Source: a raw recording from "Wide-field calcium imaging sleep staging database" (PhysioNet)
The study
A collection of GCaMP recordings from 12 mice at 16.81 Hz, each 10 s epoch scored by the authors as wake, NREM sleep, REM sleep or artefact. As its title says, it is a sleep staging database.

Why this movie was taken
It is one minute of one recording of mouse Ms4, picked to include a change of state if there was one, not for what it shows; it may be uneventful. It is live widefield imaging of the whole dorsal cortex, as processed by the authors; GCaMP reports calcium and single cells are not resolved. Authors' scoring: awake 0-20 s, NREM sleep 20-30 s, awake 30-60 s. No stimulus is mentioned; the GCaMP line is not given. Single panel, front of the brain apparently up; outside the brain is black. Mid-grey is baseline, white +2.5%, black -2.5%, one contrast throughout. There are 504 frames over 0-60 s (about 0.12 s apart), each the mean of 2, enlarged 4-fold. Scale not recorded. The whole-brain mean appears to have been removed, so shared slow waves are hidden and regions can look opposed.

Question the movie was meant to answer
How does calcium signal vary over the dorsal cortex in space and time during this minute, and does its pattern differ between epochs scored as awake and NREM sleep?

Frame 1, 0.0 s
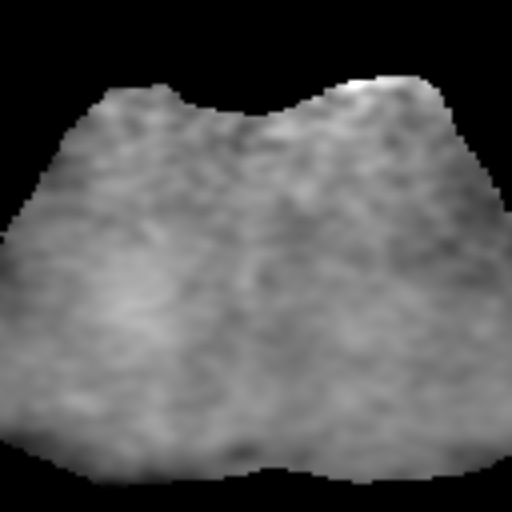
The dorsal cortex of a mouse is being filmed as a sheet of neuronal populations, with frontal and motor areas anteriorly, somatosensory areas more laterally and in the middle, and retrosplenial and visual areas posteriorly. When neurons fire, calcium enters through voltage-gated channels and synaptic receptors, and GCaMP brightens, so each point sums the calcium of many cell bodies, dendrites and axons. Thalamic input, local recurrent circuits and callosal connections tie areas together, often in mirrored pairs across the midline. In other work, neuromodulators such as acetylcholine and noradrenaline keep the waking cortex relatively desynchronised; as they fall in NREM sleep, neurons alternate together between active and silent periods, producing slow waves. The recording asks whether that shift is visible here, although removing the whole-brain mean leaves only regional departures from it.

The authors score this moment as awake, and the cortex sits close to baseline. One hemisphere carries a broad, faint calcium elevation in its middle to posterior part, probably somatosensory to parietal cortex, with only a weaker counterpart opposite, while the lateral margins are slightly low. The fine anterior mottling and bright frontal rim may be noise or edge effects rather than neuronal activity. One frame cannot establish the state.

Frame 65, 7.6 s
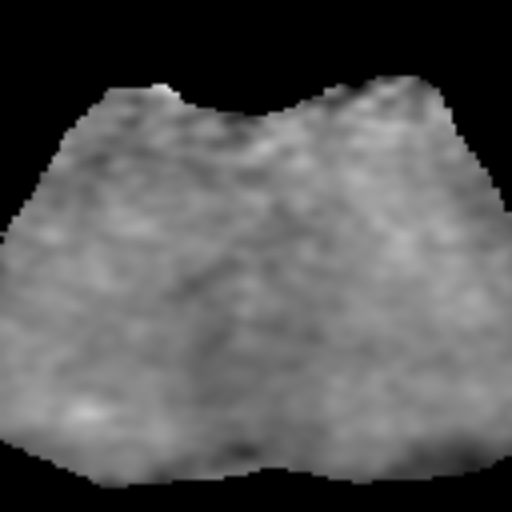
The awake cortex keeps shifting its balance of activity between regions, and the largest shift is a two-sided frontal rise. The opening middle elevation fades over about a second as posterior cortex, probably visual and neighbouring parietal areas, becomes relatively high in both hemispheres while frontal cortex is low. The peak jumps backward rather than gliding, so one area probably gives way to another. Frontal cortex then climbs from about -0.5% near 2 s to +0.7-0.8% on both sides by 3.2-3.5 s, leading slightly in one hemisphere at 2.6 s, and mostly fades by 5.5 s. Meanwhile the middle territory is relatively low, mainly in one hemisphere. At 7.6 s lateral sensorimotor cortex rises in the hemisphere opposite the opening elevation, while medial posterior cortex, probably retrosplenial, is low.

A posterolateral patch, probably visual cortex, stays 0.6-0.9% high from 1.4 s to about 7 s, then weakens by 7.6 s. Sustained local activity could explain it, but so could residual blood-volume signal. Shared corticothalamic and callosal drive may underlie the mirrored frontal rise. Because the global mean is removed, a low region need not be silenced.

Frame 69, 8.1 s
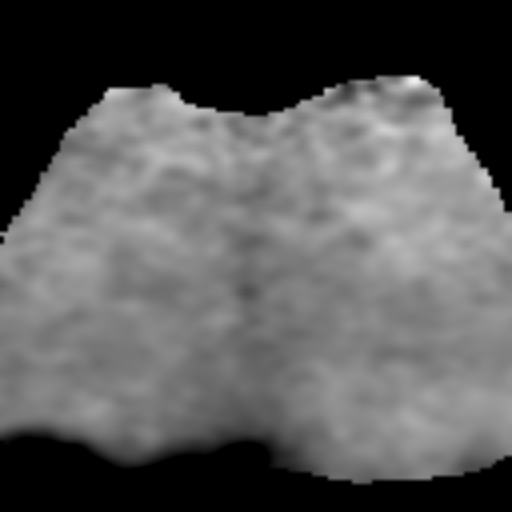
The awake cortex raises frontal to lateral sensorimotor activity in both hemispheres over this half second, while its posterior border drops in a way that is probably not neuronal. Lateral cortex climbs from about +0.3 to +0.7% in the hemisphere that led at 7.6 s and from below baseline to about +0.35% in the other, with frontal cortex reaching about +0.5% on both sides by 8.1 s. Shared thalamic or callosal drive could do this. The middle territory hardly changes, so mean removal alone, which would lift all areas equally, cannot produce the pattern.

From 7.8 s one hemisphere's posterior margin and the adjoining midline fall to the -2.5% limit and stay there, while the opposite margin, low at 7.6 s, recovers. Such a sharp drop, confined to the rim and opposite in sign on the two sides, is better explained by slight brain or head movement, possibly with shifting blood in the large venous sinuses near this border, than by neurons falling silent. An awake mouse may well be moving, but no behaviour is shown.

The posterolateral, probably visual, patch fades from 7.8 s. With the rim disturbed, that fading cannot be securely assigned to falling local activity.

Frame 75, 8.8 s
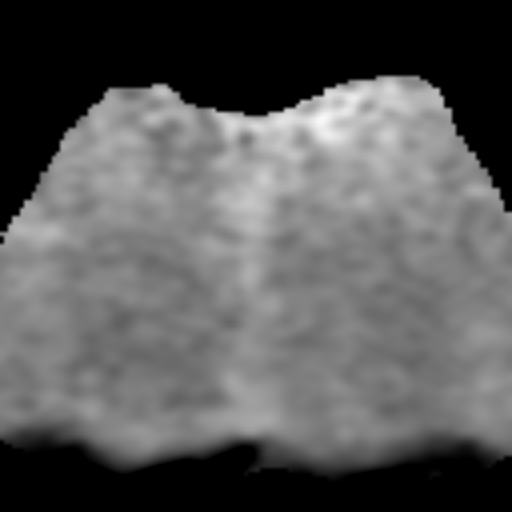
The awake cortex brings its two-sided frontal to lateral sensorimotor rise to a peak at 8.3-8.6 s and then loses it laterally, while its midline and borders fluctuate too fast to read simply as calcium. Lateral cortex reaches about +0.9% in the leading hemisphere and +0.5% in the other, then falls to about +0.3% on both sides by 8.8 s, and from 8.5 s the middle territory is slightly low in both hemispheres. Shared corticothalamic or callosal drive could produce this mirrored pattern.

The midline darkens to 8.3 s, loses its dark contrast at 8.5 s, darkens again at 8.6 s and is brighter than its surroundings by 8.8 s. The superior sagittal sinus runs along this seam, so small movement or pulsing blood volume probably changes the light it absorbs. GCaMP signals usually decay too slowly for such narrow, repeated reversals. The posterior drop now reaches the other hemisphere's margin too, so the earlier sign difference between sides did not last; movement remains the likely cause. One frontal rim swings from low to high by 8.7 s and is probably contaminated by movement, as is the frontal signal just behind it.

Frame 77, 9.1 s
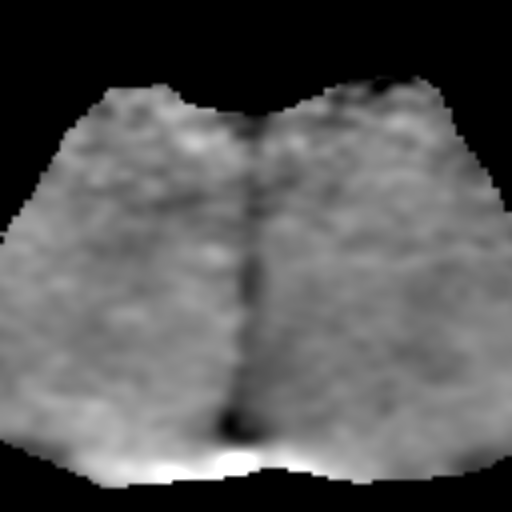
The awake cortex loses the last of its lateral sensorimotor elevation on both sides, while the brain probably still moves slightly within the skull or under the camera and dominates the signal. Lateral cortex is near its shared mean by 9.1 s, within about three quarters of a second of its peak, compatible with firing subsiding and GCaMP decaying.

The posterior margin rises from below -2.5% to about -1% laterally and near baseline at the midline by 8.9 s, then exceeds +2.5% near the midline by 9.1 s, while the frontal rim of one hemisphere swings from high to low. Opposite reversals at the front and back suggest a shift partly along the head-to-tail axis, though the posterolateral corners stay low, so it is not uniform. The midline darkens first at its two ends, then along its length. Its darkest point, beside the bright rim, probably lies near where the large venous sinuses meet; their displacement or changing blood volume would fit this pairing.

One hemisphere's medial posterior cortex rises slightly, while the other stays a little low. Unequal local activity could do this, but so could the same movement.

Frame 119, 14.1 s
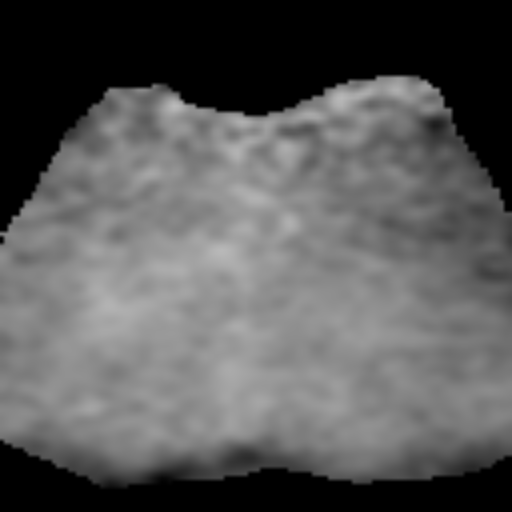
The awake cortex settles after the movement-like disturbance, and its regional balance shifts from posterior areas toward the middle. The midline and posterior rim keep reversing until about 9.9 s and are quiet by 10.4 s. Anterior lateral cortex of one hemisphere is low, about -0.5%, as this ends. Posterior to posterolateral cortex, probably visual, is faintly high in one hemisphere at 10.4 s, flattens, then rises on both sides together from 11.6 to 12.4 s, while lateral cortex just anterior to it is relatively low. By 13.2 s the middle territory, probably somatosensory to parietal, is raised by about 0.5% on both sides along with posterior cortex, and the rise is broader and flatter by 14.1 s, when one frontolateral region has become low. Shared thalamic or callosal drive could produce these mirrored patterns.

Vessels and movement still intrude. The midline darkens again from 12.9 s, with a thin curved line in one hemisphere at 13.2 s, probably a pial vessel; both are gone by 14.1 s. A midline spot, dark at 9.9 s, appears bright at 11.6 s, as a slightly displaced structure would. One posterolateral corner stays low through 12.4 s, too close to the edge to call neuronal.

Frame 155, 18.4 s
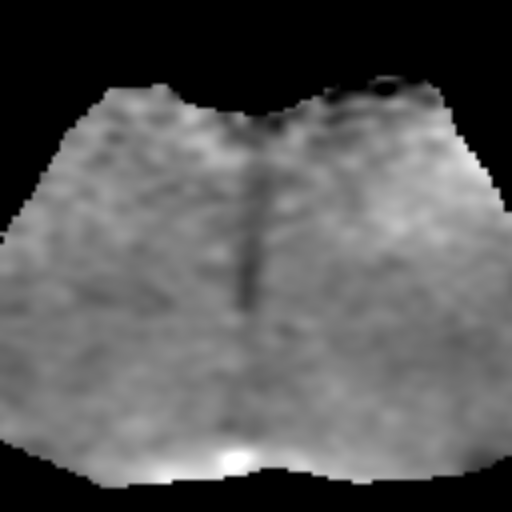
The awake cortex shifts from the shared middle-region rise to unequal activity between hemispheres. That rise flattens by 15.5 s, when a lateral patch, probably somatosensory, reaches about +0.7% in one hemisphere, although it touches the margin. From 16.5 to 17.9 s posterior cortex in the other hemisphere, probably visual, strengthens to about +0.7% while lateral cortex just anterior to it is low. Its persistence fits sustained local firing plus slow GCaMP decay, perhaps driven by thalamic or recurrent input. It fades by 18.4 s as frontal to lateral sensorimotor cortex rises opposite, although the brightest part touches the margin and may include movement.

Medial posterior cortex, probably retrosplenial, dips only briefly around 16 s and is raised again by 17.9 s, mainly on the side of the posterior patch. The midline beside it stays dark from 15 s through 18.4 s, which could reflect sinus blood volume or sustained displacement. The settling at 14.1 s was brief: the posterior rim is near or below -2% from 14.7 to 15.9 s, recovers, then exceeds +2.5% at 18.3 s with one frontal rim low, again suggesting front-to-back movement. The rim plunge brings no sensorimotor rise, so the two need not go together. None of this establishes a drift toward sleep.

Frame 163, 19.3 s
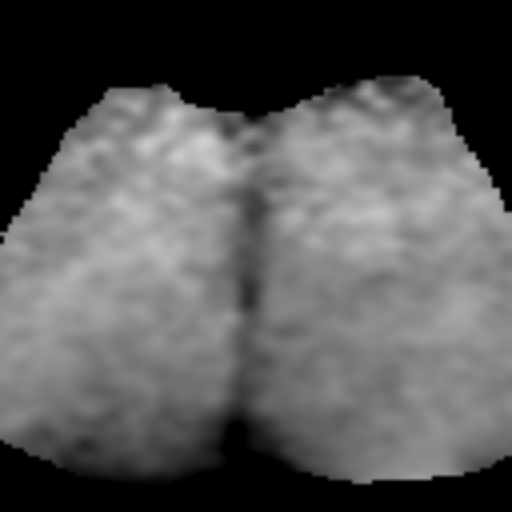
The awake cortex's frontal to lateral sensorimotor elevation spreads from one hemisphere to a more two-sided pattern. The first hemisphere's signal stays high, near +0.9%, through 19.0 s, with a fairly sharp posterior limit, while its brightest part leaves the margin, which makes a purely edge-related origin less likely. Meanwhile the opposite frontal to lateral cortex, probably motor and somatosensory, rises from 18.5 s to about +0.5% by 19.0 s. Callosal or shared thalamic drive could recruit both sides, though mean removal may add to the broad rise once posterior values plunge.

That plunge is probably not neuronal. The posterior rim falls from above +2.5% to near baseline by 18.7 s, then to the -2.5% limit near the midline by 19.2 s, mainly in the hemisphere gaining the elevation, while the low frontal rim opposite only begins to recover. This again favours front-to-back movement. The sensorimotor rise starts before the rim falls, so the plunge did not create it. The darkening shades smoothly into cortex and the midline deepens along its length, so changing venous blood volume could contribute.

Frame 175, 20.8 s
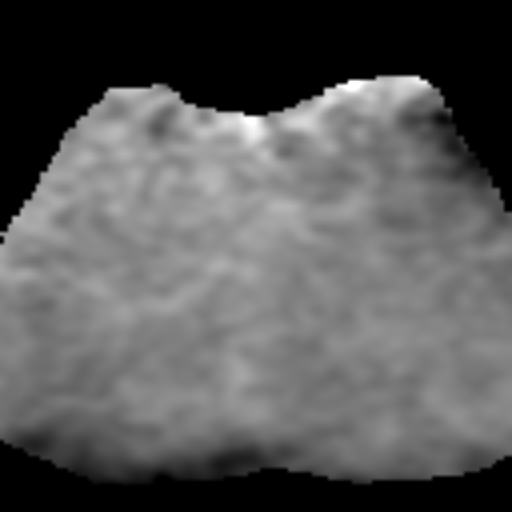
The two-sided frontal to sensorimotor elevation becomes one-sided as the scoring passes from awake to NREM sleep at 20 s. The hemisphere that rose first falls steadily in its lateral cortex, from about +0.7% at 19.2 s to below its shared mean by 20.6 s. The other stays near +0.5-0.6% from frontal to lateral and middle cortex until 20.4 s, with a fairly sharp limit against lower posterior cortex, and still carries about +0.2-0.3% at 20.8 s. Falls lasting one to two seconds are slower than GCaMP decay after a single stop, so firing probably winds down gradually and at different times in the two hemispheres.

The midline darkening fades progressively from 19.3 to 20.4 s, consistent with sinus blood volume recovering or tissue settling back. Movement probably persists: one frontal rim and the anterior midline brighten from 20.3 s while that hemisphere's frontolateral margin drops, and the posterior rim, lowest at 20.4 s on both sides, stays low.

Scoring covers whole 10 s epochs, so this uneven decline cannot be taken as sleep onset. No slow-wave pattern is evident yet, but waves shared across the cortex would be hidden.

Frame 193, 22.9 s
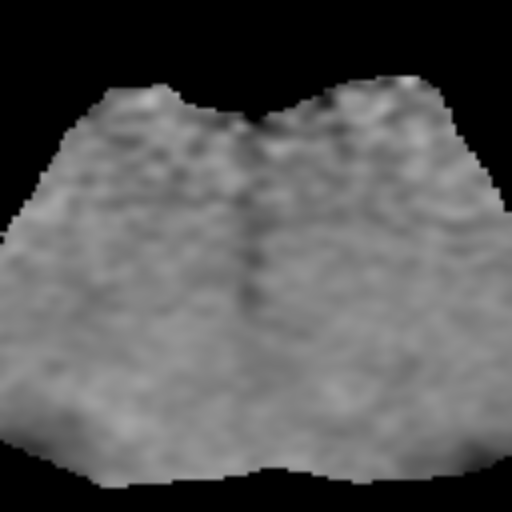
Early in the epoch scored as NREM sleep, the cortex loses the last of its one-sided sensorimotor elevation and becomes nearly uniform. One hemisphere's frontal cortex is still raised at 21.1 s while the opposite lateral cortex is about 0.5% low; both differences are gone by 22.5 s, when regional contrast is as weak as at any earlier moment.

Vessels or movement probably cause the largest change. The posterior rim, still low at 21.1 s, exceeds +2.5% around the midline at 21.4-21.6 s, with a paler streak along the whole seam, and the flash is gone by 21.8 s. Its fit to the superior sagittal sinus and the likely sinus confluence suggests a brief fall in light-absorbing venous blood or a small displacement. A medial cortical burst is less likely, given the extreme rim signal and rapid loss. From 22 s the posterior rim is steady, so the movement-like disturbance has probably stopped, though the anterior midline darkens progressively to 22.9 s.

One hemisphere's posterior cortex, probably visual to retrosplenial, stays faintly high to 22.2 s; this could be local firing or residue of the flash. Weak regional contrast could mean that activity is now widely shared and therefore removed, or simply low. It does not demonstrate slow waves.

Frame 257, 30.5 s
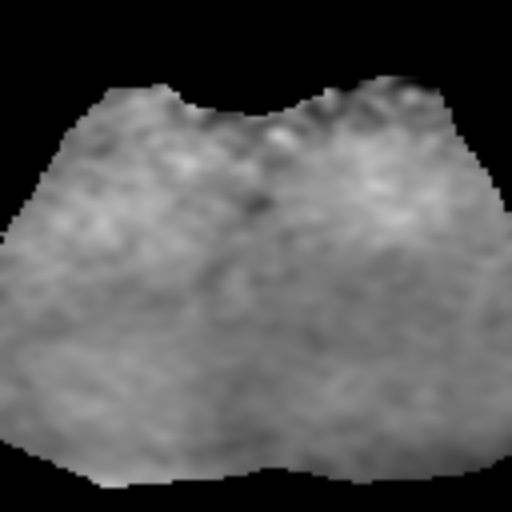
The cortex shows strong regional activity within the NREM-scored epoch: one hemisphere's lateral cortex first, then posterolateral cortex opposite, then frontal to sensorimotor cortex on both sides. Posterior cortex is faintly raised on both sides at 24 s. From 24.3 to 25.4 s lateral to middle, probably somatosensory, cortex rises by about 0.4% in one hemisphere. From 26 s a posterolateral area in the other, probably visual, climbs to about +1.6% by 27.8 s, well inside the margin, with a weaker counterpart opposite until about 28 s, while frontolateral cortex on its own side is about 0.7% low. It takes about 1.6 s to fall by half, which suggests repeated firing with GCaMP decay, since a single slow wave would usually be briefer; residual blood-volume signal is possible. The posterior rim stays steady throughout, so displacement is an unlikely cause.

The rise moves anteriorly from 29.2 s, and two-sided frontal to sensorimotor patches are forming by 29.9 s, before scoring returns to awake at 30 s. By 30.5 s lateral cortex is about 0.7% high on both sides, close to the pattern at 19 s. Arousal-related drive could produce this, and its early start would fit an awakening shortly before the boundary, but epoch scoring cannot date that. The midline darkening mostly fades by 29.2 s.

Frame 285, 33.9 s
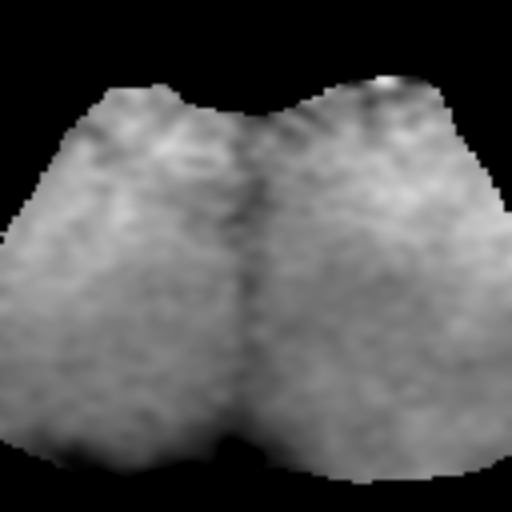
The cortex, again scored as awake, sustains its two-sided frontal to sensorimotor activity, so the pattern at 30.5 s was not a single-sample fluctuation. Lateral, probably somatosensory, cortex is about 0.8% high on both sides at 30.7 s, weakens to about 0.5% at 32.4 s without disappearing, then rebuilds to about 1% at 33.5-33.9 s. Meanwhile the faint posterolateral, probably visual, elevation fades, and medial to parietal cortex is lowest at 33.3 s. Repeated firing through shared thalamic or callosal drive would explain the mirrored pattern; arousal or movement could supply that drive, though neither was measured. In other work, facial movement in awake mice accompanied higher calcium in somatosensory and motor cortex (PMC9653484).

The posterior rim stays steady until it brightens at 33.2 s, then falls to the -2.5% limit by 33.9 s at the midline and along one hemisphere. The midline is already dark along its length from 32.1 s, fades at 33.5 s and darkens again with the plunge. This again suggests displacement or sinus blood volume. The frontal rise precedes the plunge by seconds, so mean removal of that plunge did not create it. The two also occurred together at 8 and 19 s and may both accompany movement, but the first phase of this rise had no plunge, so the link is loose.

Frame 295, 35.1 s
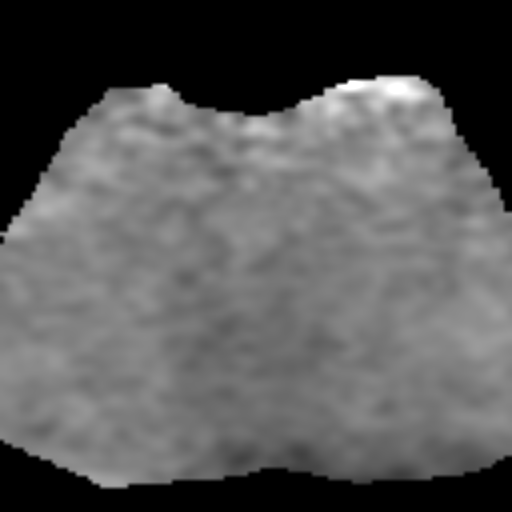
The awake cortex loses its two-sided frontal to sensorimotor activity. The elevation holds through 34.2 s at about 0.7-0.9%, is roughly halved by 34.6 s and is down to 0.2-0.3% in most areas by 35.0 s. A fall to half in about 0.4 s fits firing subsiding and GCaMP decaying as calcium is cleared. Only one hemisphere's frontal cortex stays near +0.9%, and it lies just behind a brightening rim, so movement may sustain it. Medial posterior cortex, probably retrosplenial to parietal, is lowest at 34.6 s, about -0.5%, then begins to recover. The two hemispheres fall together, unlike the staggered decline around 20 s, and this flattening lies within an awake-scored epoch, so loss of the pattern is not specific to sleep.

The posterior low spreads along both hemispheres' margins by 34.2 s, then recovers in one hemisphere by 35.1 s and only partly in the other, as one frontal rim brightens, again favouring displacement. The midline mostly clears by 34.2 s while the posterior margin is still deeply low, so a single sinus blood-volume change probably does not explain both.

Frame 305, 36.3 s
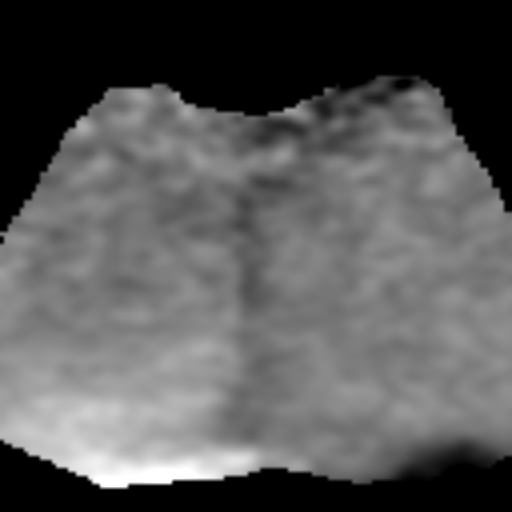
Posterior cortex in one hemisphere, probably visual and neighbouring parietal to retrosplenial areas, brightens in this awake-scored epoch, but mostly as an inward extension of a movement-like change at its border. The medial posterior low fades by 35.9 s. A faint posterior rise appears from 35.5 s, before the adjoining rim reaches about +2% or more at 36.0 s, yet from 35.7 s the signal is already greatest at the rim and declines steadily inward. Deeper cortex rises last, to about +0.6% by 36.3 s, stopping near the midline. Gradual displacement or falling blood volume explains this gradient most simply; some local firing with accumulating GCaMP signal remains possible.

The rim flash itself is probably not neuronal. The opposite posterolateral margin falls to about -2% by 36.3 s as that hemisphere's frontal rim swings from high to low, so the brain probably tilts or rotates as well as shifting front to back. The midline, pale from 35.4 to 36.0 s, is dark by 36.3 s, fitting sinus displacement or changing blood volume; its darkening also sharpens the rise's apparent medial limit.

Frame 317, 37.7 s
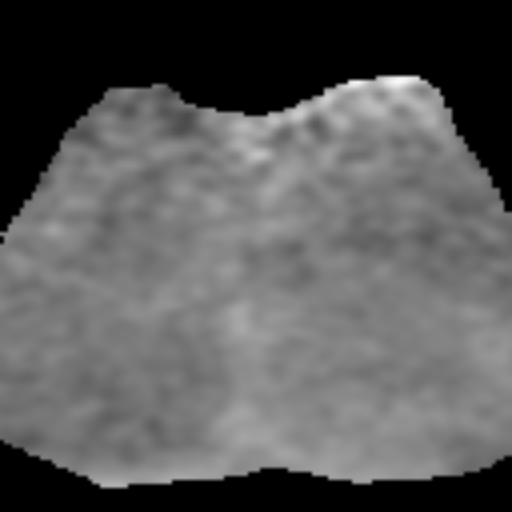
The awake cortex returns close to its shared mean as the one-sided posterior rise collapses, mostly by 36.7 s and nearly completely by 37.0 s. Cortex inside the border falls in step with the rim, and the opposite low corner and the dark midline recover over the same period. Local firing subsiding with GCaMP decay could produce this speed, but the shared timing strengthens the case that displacement, probably with shifting sinus blood, caused most of the rise. No separate visual patch outlasts the rim flash.

In the opposite hemisphere, lateral sensorimotor cortex becomes about 0.3-0.4% low by 37.0 s and stays so through 37.5 s, while more posterior lateral cortex is faintly high; the low is more diffuse by 37.7 s. Reduced local drive is a plausible cause, although haemodynamic signal could contribute. That hemisphere's frontal rim brightens from 37.2 s and the posterior midline turns slightly pale by 37.7 s, suggesting small movements continue.

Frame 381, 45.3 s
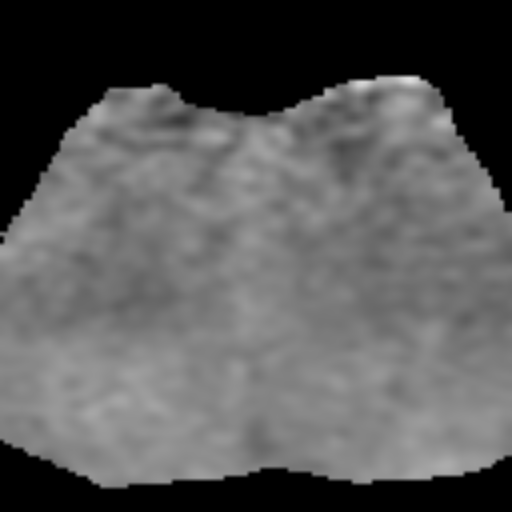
The awake cortex moves from a broad middle-to-posterior rise, through lateral activity, to a two-sided posterior rise. Middle to posterior cortex is modestly raised on both sides at 39.0 and 40.2 s, at first more in one hemisphere, but the low frontal rim and darkened midline point to displacement or sinus blood volume contributing. The contrast flattens by 41.5 s. Lateral to middle, probably somatosensory, cortex is then raised from 42.2 s, mainly in one hemisphere, and on both sides at 43.3 s by about 0.5%, fading by 44.0 s, while medial posterior cortex is low.

The posterior rim falls to the -2.5% limit by 43.3 s, as the two-sided rise peaks, mainly at the midline and in one hemisphere, and is recovering by 44.0 s. This fourth pairing of a sensorimotor rise with a posterior plunge, after those at 8, 19 and 34 s, fits both accompanying movement, although behaviour was not recorded.

By 45.3 s the plunge has cleared, and posterior, probably visual to parietal, cortex is mildly high bilaterally, behind relatively low lateral cortex. Without a rim flash, shared thalamic or callosal drive is a plausible cause, though recovering blood volume could contribute.

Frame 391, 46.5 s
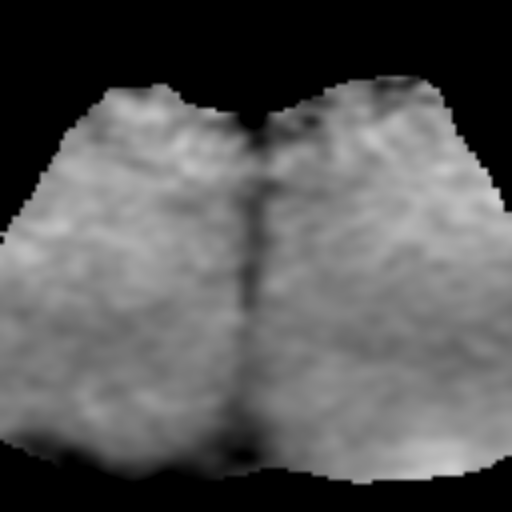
The awake cortex shifts its balance from posterior to frontal and sensorimotor areas. Posterolateral cortex in one hemisphere, probably visual, strengthens to about +0.7% at 45.6-45.9 s, well inside the border, then falls to its shared mean by 46.5 s, as brief local firing with GCaMP decay would. From 45.9 s lateral sensorimotor cortex rises on both sides almost together, reaching about 0.7% by 46.5 s, with frontal cortex following mainly in one hemisphere. Shared thalamic or callosal drive is a plausible cause.

The posterior rim dips briefly at 45.9 s, partly recovers by 46.2 s, then plunges in one hemisphere by 46.5 s while the opposite posterolateral margin brightens, suggesting tilt or rotation. The lateral rise keeps building through that recovery, so it does not simply mirror the rim. This fifth pairing again fits movement, though none was measured.

Thin oblique lines, probably pial veins draining toward the sinus, are clearest at 46.2 s but fade as the midline deepens. One uniform venous blood-volume change is therefore unlikely; displacement probably contributes.

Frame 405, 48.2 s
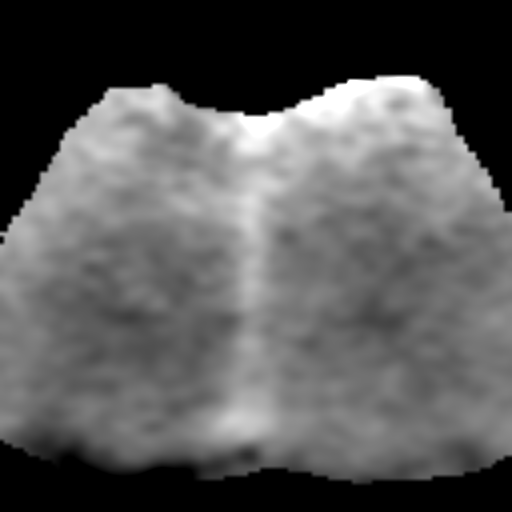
The awake cortex loses its lateral sensorimotor elevation at different speeds in the two hemispheres, while frontal cortex stays raised and middle to posterior cortex becomes low on both sides. Lateral cortex peaks at 0.9-1.0% at 46.9 s. One side is near 0.3% by 47.4 s and at its shared mean by 47.6 s, a speed that fits firing subsiding with GCaMP decay; the other still carries about 0.6% at 47.6 s and 0.35% at 48.2 s. Frontal cortex remains 0.6% or more high on both sides at 48.2 s, although in one hemisphere a very bright rim adjoins it. The mirrored middle-to-posterior low begins at 47.0 s and deepens to about -0.5% by 48.2 s. It persists around 47.2-47.4 s when the rim has partly recovered. Reduced shared thalamic or callosal drive is plausible, as is a haemodynamic or movement contribution.

Movement probably dominates the borders. The midline clears by 47.0 s, darkens for a single sample at 47.2 s with a bright sliver of posterior rim, turns pale at 47.6 s, weakens, and is brightest by 48.2 s, as one frontal rim repeatedly saturates. The posterior low, one-sided at 46.8 s, involves both hemispheres at 47.6 s, suggesting that tilt gives way to front-to-back displacement. Because the midline is pale while the posterior rim is low, the two need not darken together, further weakening a single blood-volume explanation.

